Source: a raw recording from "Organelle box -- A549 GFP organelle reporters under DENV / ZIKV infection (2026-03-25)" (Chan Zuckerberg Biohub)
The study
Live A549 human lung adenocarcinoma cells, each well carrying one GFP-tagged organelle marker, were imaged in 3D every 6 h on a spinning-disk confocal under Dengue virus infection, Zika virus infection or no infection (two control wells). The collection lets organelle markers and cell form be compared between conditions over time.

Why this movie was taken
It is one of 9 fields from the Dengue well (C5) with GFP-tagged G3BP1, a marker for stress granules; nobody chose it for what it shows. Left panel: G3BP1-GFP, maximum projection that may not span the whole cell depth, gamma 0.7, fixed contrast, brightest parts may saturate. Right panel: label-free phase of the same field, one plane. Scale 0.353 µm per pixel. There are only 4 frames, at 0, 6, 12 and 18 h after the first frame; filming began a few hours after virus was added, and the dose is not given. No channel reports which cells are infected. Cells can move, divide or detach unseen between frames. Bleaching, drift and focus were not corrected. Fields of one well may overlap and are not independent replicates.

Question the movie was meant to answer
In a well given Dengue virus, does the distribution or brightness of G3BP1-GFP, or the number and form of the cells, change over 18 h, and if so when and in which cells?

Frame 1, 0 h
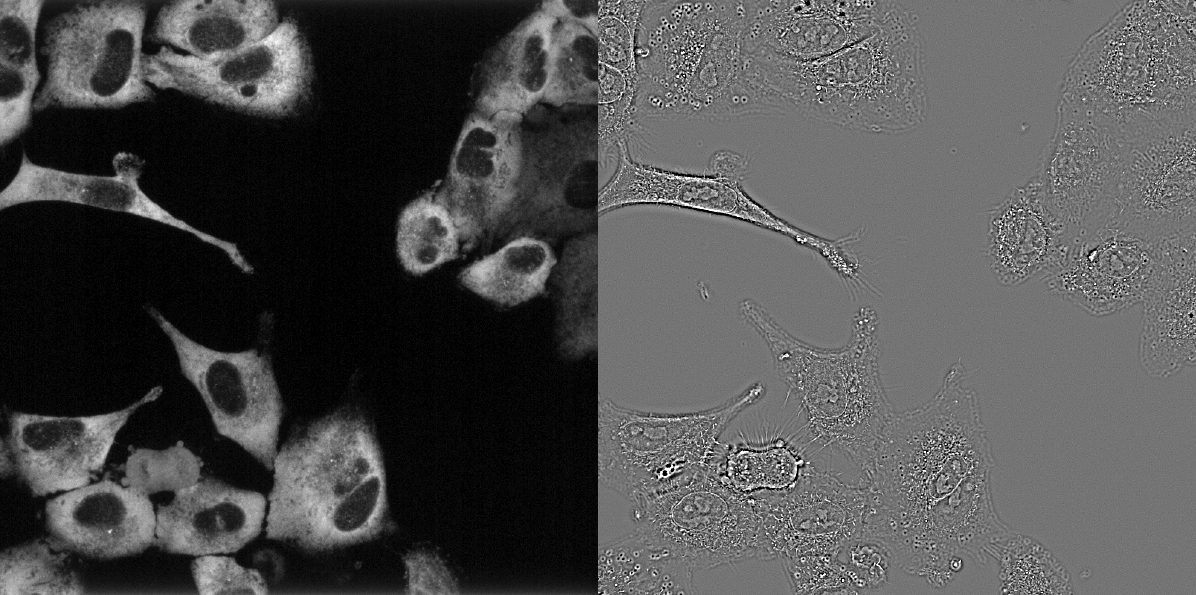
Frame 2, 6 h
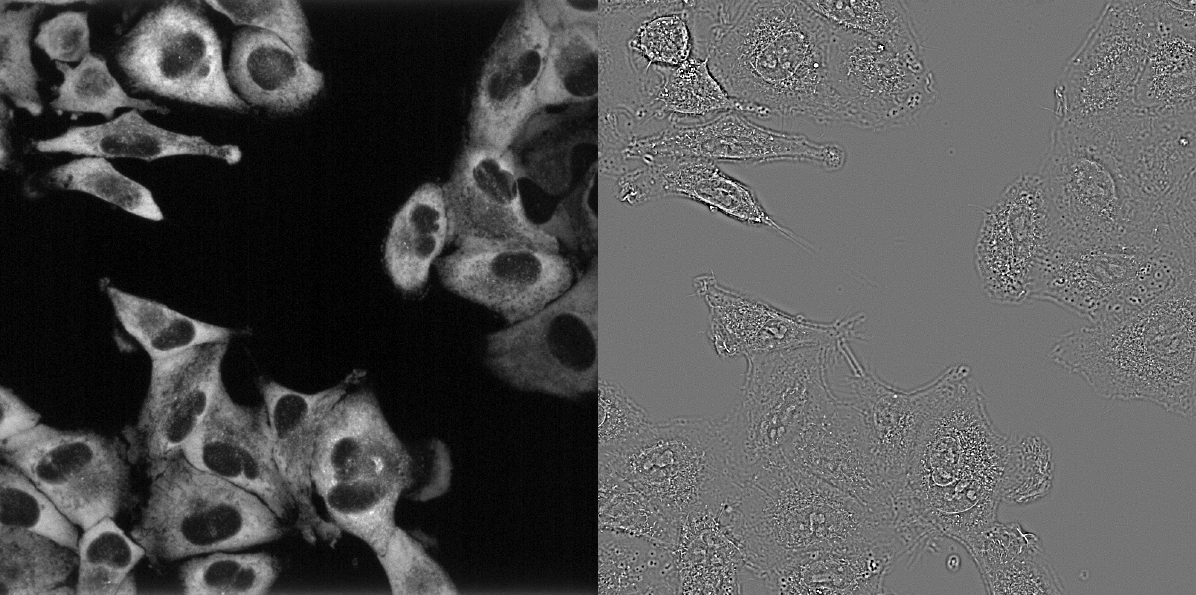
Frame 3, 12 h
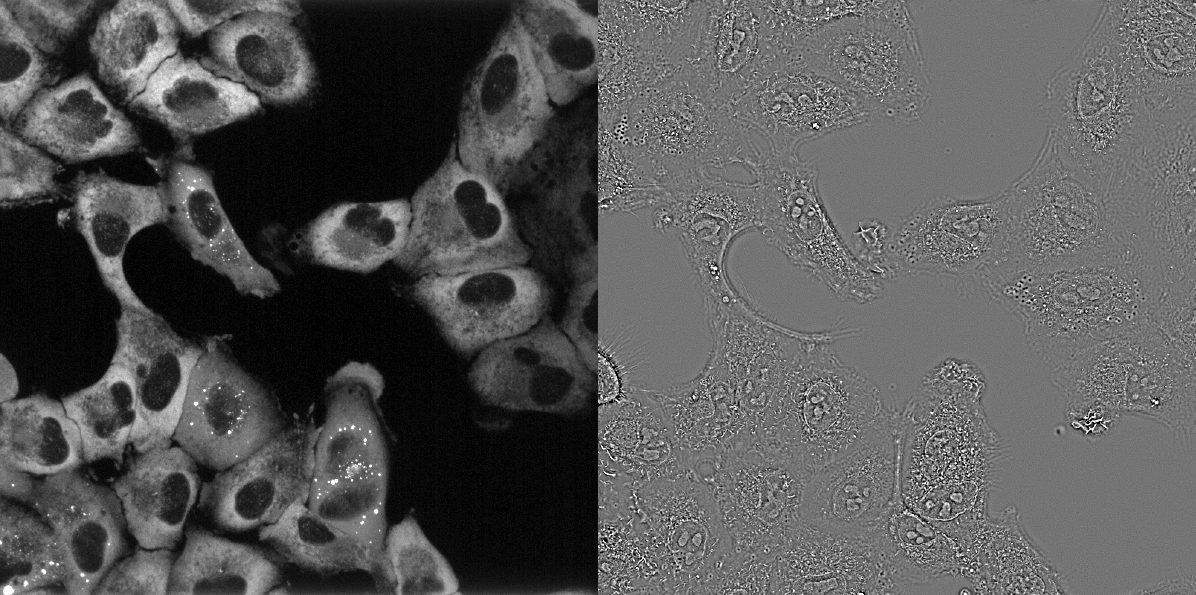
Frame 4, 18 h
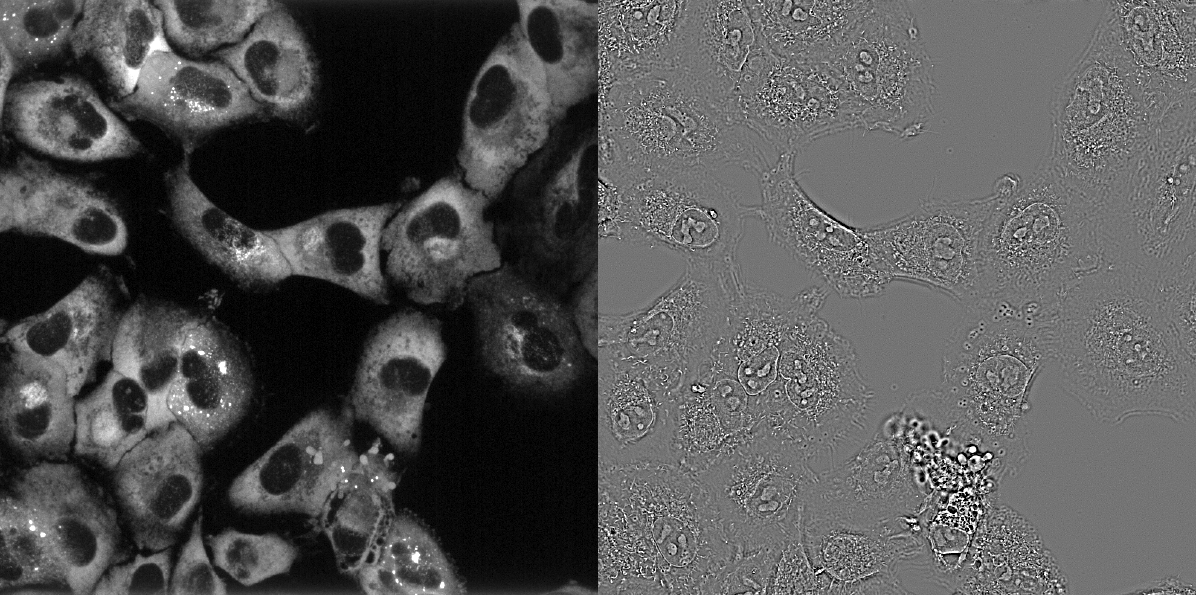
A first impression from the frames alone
Scattered compact dots are replaced by a juxtanuclear meshwork. At 12 h this cell has discrete round puncta spread through the cytoplasm beside the nucleus. At 18 h, probably the same cell has few scattered dots and a dense reticulated deposit against the nucleus. Ordinary stress granules usually fuse into larger round bodies or dissolve, so a meshwork is unusual. Dots may have been transported inwards, or dissolved while G3BP1 re-bound to a membrane-rich compartment. Identity across the 6 h gap is inferred from position and shape.

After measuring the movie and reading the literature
Stress-granule dots give way to perinuclear mesh
In a dengue-treated well, three of five dotted cells compared six hours apart had lost most dots of a stress-granule protein and gained a bright patch beside the nucleus, net-like in the cell first reported; the cause is untested.

What could not be tested comes first. There is no viral, ER, dsRNA or microtubule marker, only a maximum projection, and 6 h between frames. Infection of any cell, the route of G3BP1 and the nature of the mesh are therefore untested.

G3BP1 is normally spread through the cytoplasm and gathers in granules when translation stops. In the named cell it forms compact dots at both ends of the nucleus at 12 h; at 18 h a fine net-like patch lies against one side. Bright material became less spread, 27.8 to 20.2 px, but the number of bright objects rose from 23 to 30 and their solidity hardly changed, 0.82 to 0.78. The mesh form is thus a visual judgement, and small granules stacked in projection could produce it. Four nucleoli match across the gap with a 34 degree turn (2.2 px), but a flipped match is nearly as good (2.3 px), so identity is likely only.

Of five dotted Dengue cells compared, three lost most dots and gained a juxtanuclear patch: this one and two in DENV_8. One in DENV_6 lost dots without a bright patch, and one in the main movie, uncertainly matched, kept coarse dots. Cells were picked after seeing the outcome. One further cell gained a mesh with no dots 6 h earlier. In Zika, two of two compared cells kept their dots.

By eye, patches occur in all three Dengue fields, which share one well, and in neither of two uninfected fields. My detector did not confirm this: 9/30, 15/28 and 14/59 nuclei in Dengue against 16/53 and 12/38 in controls at 18 h, because it also flags bright neighbours. Dot counts do separate at 18 h: 9/30, 11/28 and 6/59 in Dengue, 25/44 in Zika, 0/53 and 0/38 in controls, although one control had 5/35 at 6 h.

The best guess is that granules disperse and G3BP1 is then held where the virus replicates. One DENV_8 cell favours this over piling up, because its dots and its faint early patch lay on opposite sides of the nucleus. Packed granules and late stress remain open. The dots may be RNase L-dependent bodies, known in A549 cells.

The record has no paper. The nearest known work shows G3BP1 with Zika dsRNA and replication complexes in fixed cells. What is left as new is the dots-then-patch order in three living cells, not a rule for Dengue infection.

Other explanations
1. Small granules carried inwards and packed, looking net-like in a maximum projection: about 0.25. For: a main-movie cell near (170,90) has many small dots packed on one side of the nucleus at 18 h; in the target the object count rises and solidity barely changes. Against: opposite-side patch in one DENV_8 cell; by eye the texture is finer than the dots. Not testable without z-planes.
2. Late stress or pre-death clumping, not specific to replication sites: about 0.2. For: one cell in the field is blebbing at 18 h. Against: the target is spread, with nucleus and nucleoli intact in phase.
3. Different cells at 12 and 18 h: about 0.1. Against: nucleolar pattern and place; the flipped match keeps it open.
4. Focus, display or GFP artefact: about 0.05. Against: sharpness stable; no similar patch seen by eye in controls at equal contrast.
Not exclusive of these: the 12 h dots may be RNase L-dependent bodies, small G3BP1 dots described in A549 cells, rather than stress granules. No marker here separates them.

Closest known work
Nearest opened: PMC6613768 (passages). Zika changes the distribution of stress-granule proteins; G3BP1, diffuse in mock cells, strongly colocalises with dsRNA and co-fractionates with replication complexes; the text on Fig. 5A suggests a similar picture. Same: infection-linked G3BP1 relocation. Differs: Zika, fixed cells, no dots-then-patch order. Left as new: the order in living cells of a Dengue-treated well, in three cells, without proof of infection.
PMC4081823 (passages): G3BP1 colocalises with Dengue-2 RNA in fixed HuH-7 at 24 h, including punctate sfRNA foci; slight stress-granule induction. No time course of form in one cell.
PMC7008361 (passages): small G3BP1 RNase L-dependent bodies in A549; resembles the dots, not the mesh.
PMC13336449 (passages): perinuclear replication compartments in A549; G3BP1 bound to flavivirus sfRNA; no dot-to-mesh change in passages read.
PMC10830107 (passages): G3BP1 condensation of viral RNA; G3BP1 excluded from SARS-CoV-2 replication organelles, the opposite distribution.
PMC13497286 (passages): live G3BP1-GFP granules dissolve as MHV infection, and SFV infection, proceeds; not Dengue, no mesh in passages.
PMC5225315 (passages): Dengue represses translation in A549; stress responses uncoupled.
PMC12282152 (abstract only): an arterivirus recruits G3BP1 to replication sites.
Albornoz 2014 (not opened; reference in PMC6613768): TIA-1 at perinuclear TBEV replication sites.

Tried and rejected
Three automatic patch detectors failed to separate Dengue from controls; they flag bright neighbouring cells. They count against any claim of patch frequency, and none is made. The 'big' and 'hi' values in a check fail for the same reason. One script returned nothing and was rewritten as a check. A final search was refused because the limit was reached, so the RNase L-body and sfRNA-condensate literature was not fully searched. The pair at the top of DENV_8 in a check could not be matched as one cell and is not counted. Dotted cells at the lower left of the main movie were not compared at high zoom. The dotted cell near (350,480) of the main movie at 12 h lies close to the blebbing cell at 18 h and was not matched.

